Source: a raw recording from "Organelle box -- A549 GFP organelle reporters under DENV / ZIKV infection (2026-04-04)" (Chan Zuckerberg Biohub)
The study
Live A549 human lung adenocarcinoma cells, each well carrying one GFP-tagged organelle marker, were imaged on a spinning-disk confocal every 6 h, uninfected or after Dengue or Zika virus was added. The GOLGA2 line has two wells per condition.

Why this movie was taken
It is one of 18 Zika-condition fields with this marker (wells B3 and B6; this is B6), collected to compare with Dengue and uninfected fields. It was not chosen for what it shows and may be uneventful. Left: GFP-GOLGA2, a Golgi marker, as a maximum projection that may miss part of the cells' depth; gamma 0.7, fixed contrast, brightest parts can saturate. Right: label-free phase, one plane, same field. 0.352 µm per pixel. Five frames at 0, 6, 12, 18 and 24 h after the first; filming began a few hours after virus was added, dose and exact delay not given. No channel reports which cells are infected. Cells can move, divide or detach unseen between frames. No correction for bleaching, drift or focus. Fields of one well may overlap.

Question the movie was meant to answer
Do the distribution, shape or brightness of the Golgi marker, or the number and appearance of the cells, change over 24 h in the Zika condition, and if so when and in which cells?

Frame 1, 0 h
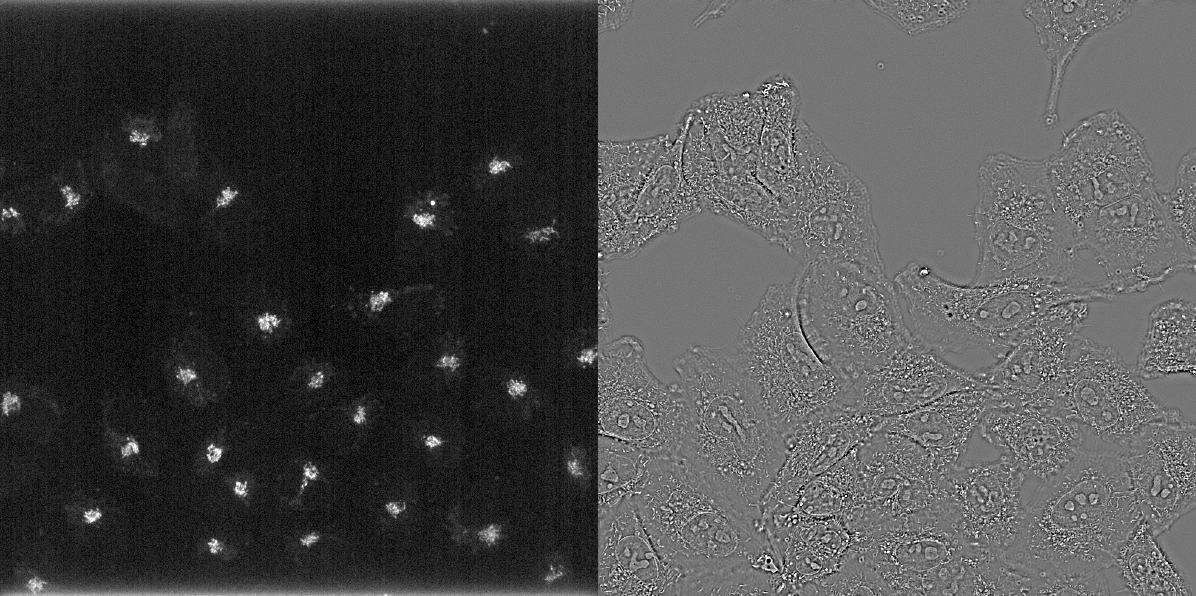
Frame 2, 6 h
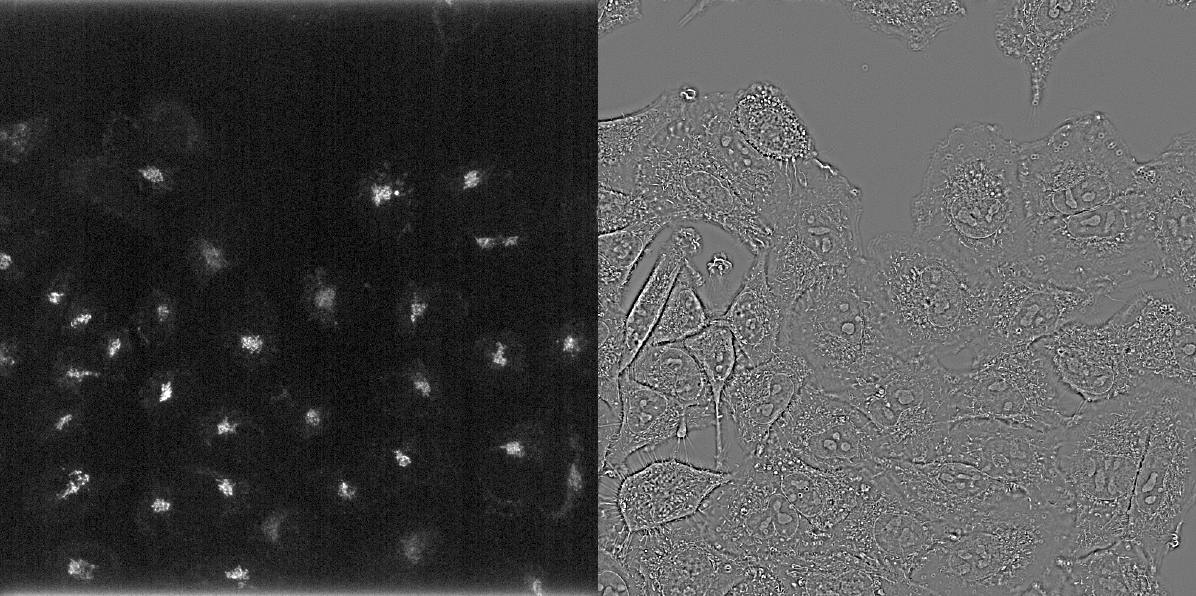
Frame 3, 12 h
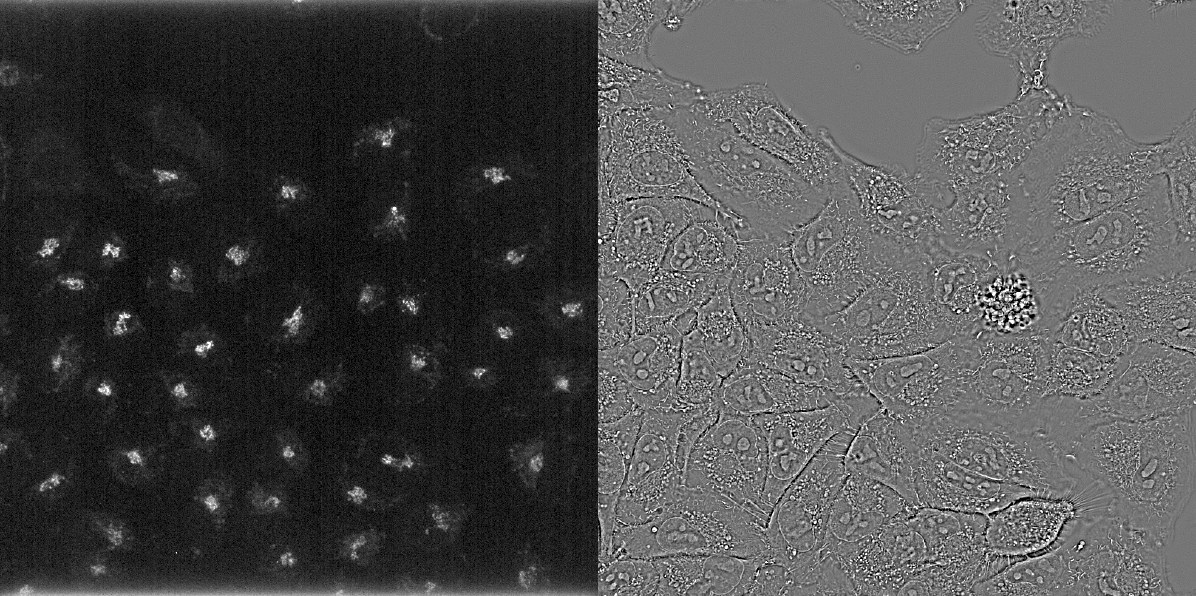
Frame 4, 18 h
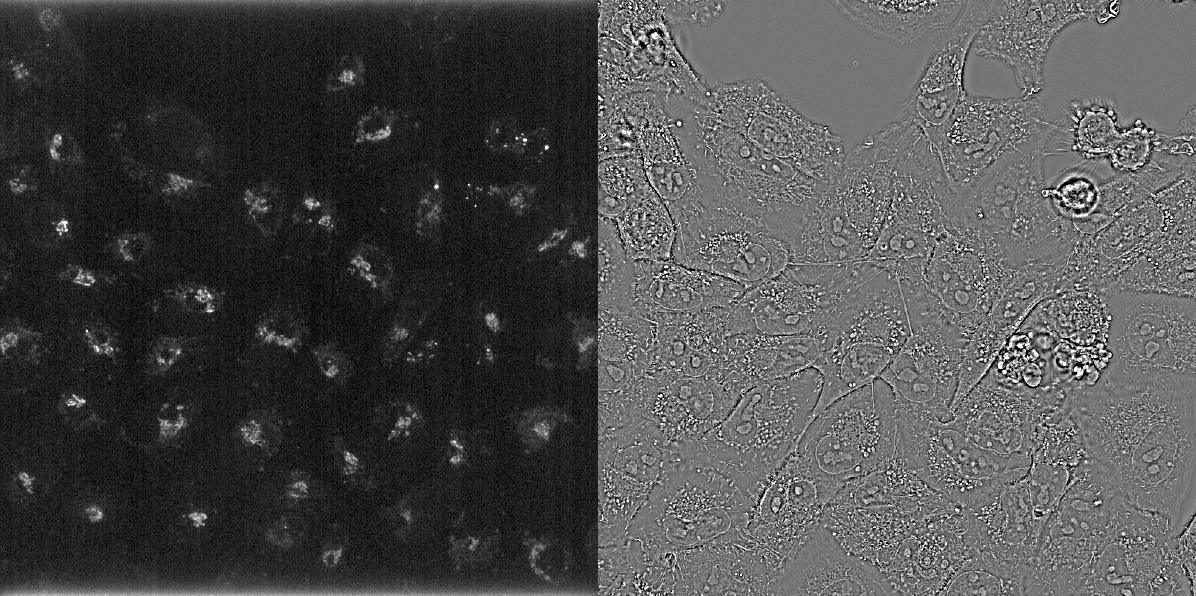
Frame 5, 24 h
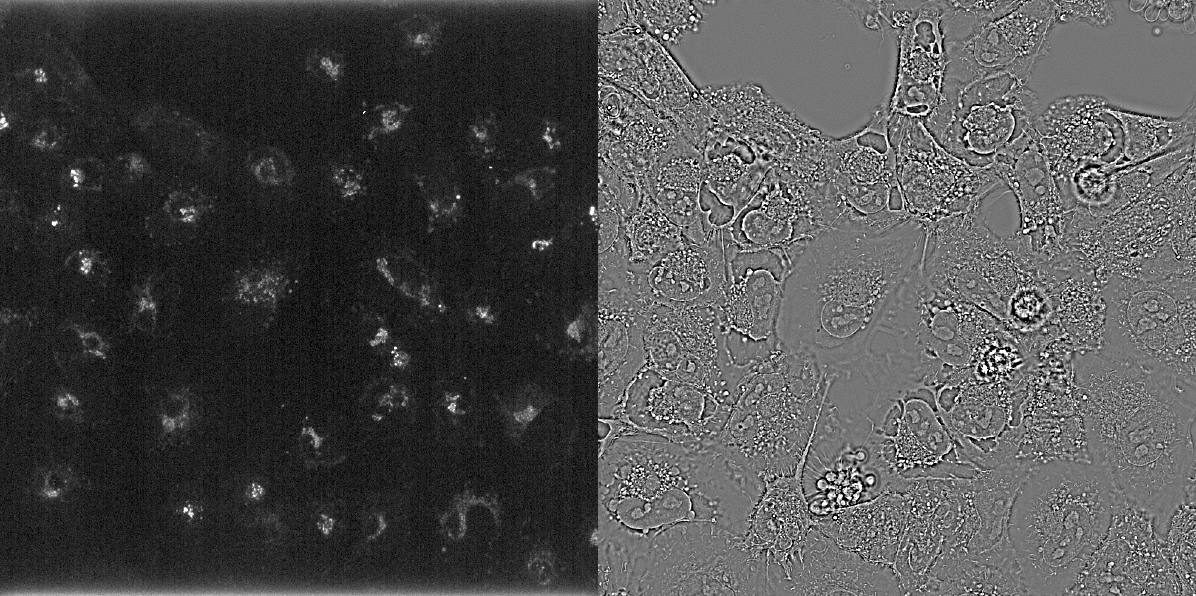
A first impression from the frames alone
The Golgi ribbon opens into arcs and partial rings around a rounded juxtanuclear zone with little marker inside. Seen: most Golgi are compact knots up to 12 h. At 18 h many are arcs, short chains or broken rings of distinct elements, often around a darker centre, and phase shows a granule-ringed zone denting the nucleus. Clearly spread Golgi rise from about 7% to 42% (earlier count). Known from other work: Zika gathers remodelled ER beside the nucleus in A549 (PMC13288479), and its compartment has Golgi at core and rim in astrocytoma cells (PMC8699624). Inference: something occupying the pericentrosomal space may push the ribbon outward, which would be displacement by a compartment rather than simple fragmentation. In some cells the dark centre could be the nucleus itself.

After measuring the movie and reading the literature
Zika-well Golgi opens into arcs and rings
Between 12 and 18 hours of filming, the Golgi in many cells of the Zika wells opens into chains, arcs and small rings (arcs or rings in 41 of 126 late Golgi images, against 3 of 93 in uninfected wells), which resembles a published rearrangement around Zika's replication compartment, although no virus marker was filmed to test that.

No channel here marks virus, ER, centrosome or DNA, so the proposed cause, a viral compartment pushing the Golgi outward, could not be tested. The one proxy I could run, a search for a smooth empty centre in phase, was negative, though weak.

What is seen is solid. The A549 Golgi is normally a tight knot beside the nucleus. In this Zika-well field it stays so through 12 h, then opens: ragged, low-solidity Golgi make up 13, 7 and 9% at 0, 6 and 12 h and 55 and 72% at 18 and 24 h. The change falls between 12 and 18 h, later than the first frame named.

With condition hidden, in two non-overlapping sets of crops, I scored arcs or rings in 16 of 44 late Golgi here and 41 of 126 late Golgi over three Zika fields in two wells, against 3 of 93 late uninfected ones; two of those three came from one cell and one ringed a nucleus. Early frames of this field gave 0 of 24. Open forms of any kind were 76 of 126 against 17 of 93, so uninfected Golgi are not all compact. Dengue does not help: its field had 6 of 21 arcs early, nearly all around nuclei of large cells, and 8 of 24 late.

Arcs are a minority. Chains and scattered Golgi are about as common (15 of 44 here), and depleted centres fall from 12 of 33 at 18 h to 2 of 18 at 24 h. Of the 41 Zika arcs, about 32 have juxtanuclear cytoplasm at the centre, 3 the nucleus wholly or partly, and 6 are unclear; a distinct rounded, granule-bordered zone is visible in only about 6 (not blind). In many cells the brightest Golgi lies inside the granule-ringed zone, so 'little marker inside' holds for some cells only.

Artefacts: dimming early and uninfected images to 55% with added noise does not produce the shape. A maximum projection can draw a ribbon around a nucleus as a ring, and explains those 3 and perhaps some unclear cases, but it applies equally to uninfected fields. Focus was not tested directly.

The nearest paper opened, PMC8699624, reports GM130 moving to the surface and/or core of a toroidal Zika compartment in astrocytoma cells; a later paper agrees, and Zika replication vesicles gather at the centrosome in A549. Reorganisation with that compartment is the best account (inference, 0.55). Generic Golgi stress and fragmentation is a serious rival (0.30). What is left as new is the live timing in A549, without a viral marker: a known kind of event in a further cell line. Cells are nested in wells and were not tracked.

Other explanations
1. Golgi stress or general ribbon expansion and fragmentation, with arcs as one random form: about 0.30. For: published for Zika and Dengue with GM130; 15 of 44 late main Golgi are chains or scatter; the declining hollow fraction suits progressive fragmentation. Against: arcs are enriched over uninfected more (11-fold odds) than open forms as a whole (4.4-fold). No compartment marker to separate it.
2. Early stress or death: about 0.09. For: blebbing and rounded cells rise in the same frames. Against: strongly rounded cells were excluded and flat cells show arcs. No death marker.
3. Projection of ribbon over or round the nucleus: about 0.04 as a whole account; explains 3 of 41 Zika arcs, possibly some of 6 unclear ones, and most early Dengue arcs.
4. Fading, focus, saturation, crowding: about 0.02. Dimming negative; uninfected cells grow denser and stay mostly compact. Focus was not tested directly.

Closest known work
Nearest, PMC8699624 (opened): Zika in SNB19 astrocytoma cells at 24 h; GM130 goes from a single contiguous unit to a more dispersed structure on the surface and/or core of a toroidal viroplasm around the centrosome, in 100% of cells with mature viroplasms; the caption of Fig. 3g' indicates the picture. Same marker and geometry. Left as new here: A549 cells, live, onset between 12 and 18 h of filming; but without a viral marker.
PMC13517270 (opened): same Golgi result (Fig. 2D caption); only MR766 consistently made a discrete toroid; the strain here is not stated.
PMC13288479 (opened): Zika and West Nile in A549; replication vesicles and modified ER gather at the centrosome as an aggresome; the passages read give no Golgi geometry.
PMC8648732 (opened): GM130 expansion or fragmentation with Dengue and Zika in other cells; no ring geometry in the passages read.
PMC10754076 (opened): ER clustering into perinuclear main compartments; essentially nothing on Golgi.
PMC8435300 (abstract only): Golgi barely visible by electron microscopy in infected glioblastoma cells.

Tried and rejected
My first statement that no uninfected Golgi was altered (0/24) did not survive a larger sample: 3/93 arcs, 17/93 open forms. Dengue as a repeat: withdrawn, since its early frames have as many arcs (6/21 against 8/24). Strict phase filter and the 0.4 centre threshold: dropped, too few cells and too strict. Radial phase texture: no hollow-specific smooth centre. Dimming as cause: rejected. Tracking across 6 h gaps was not attempted.

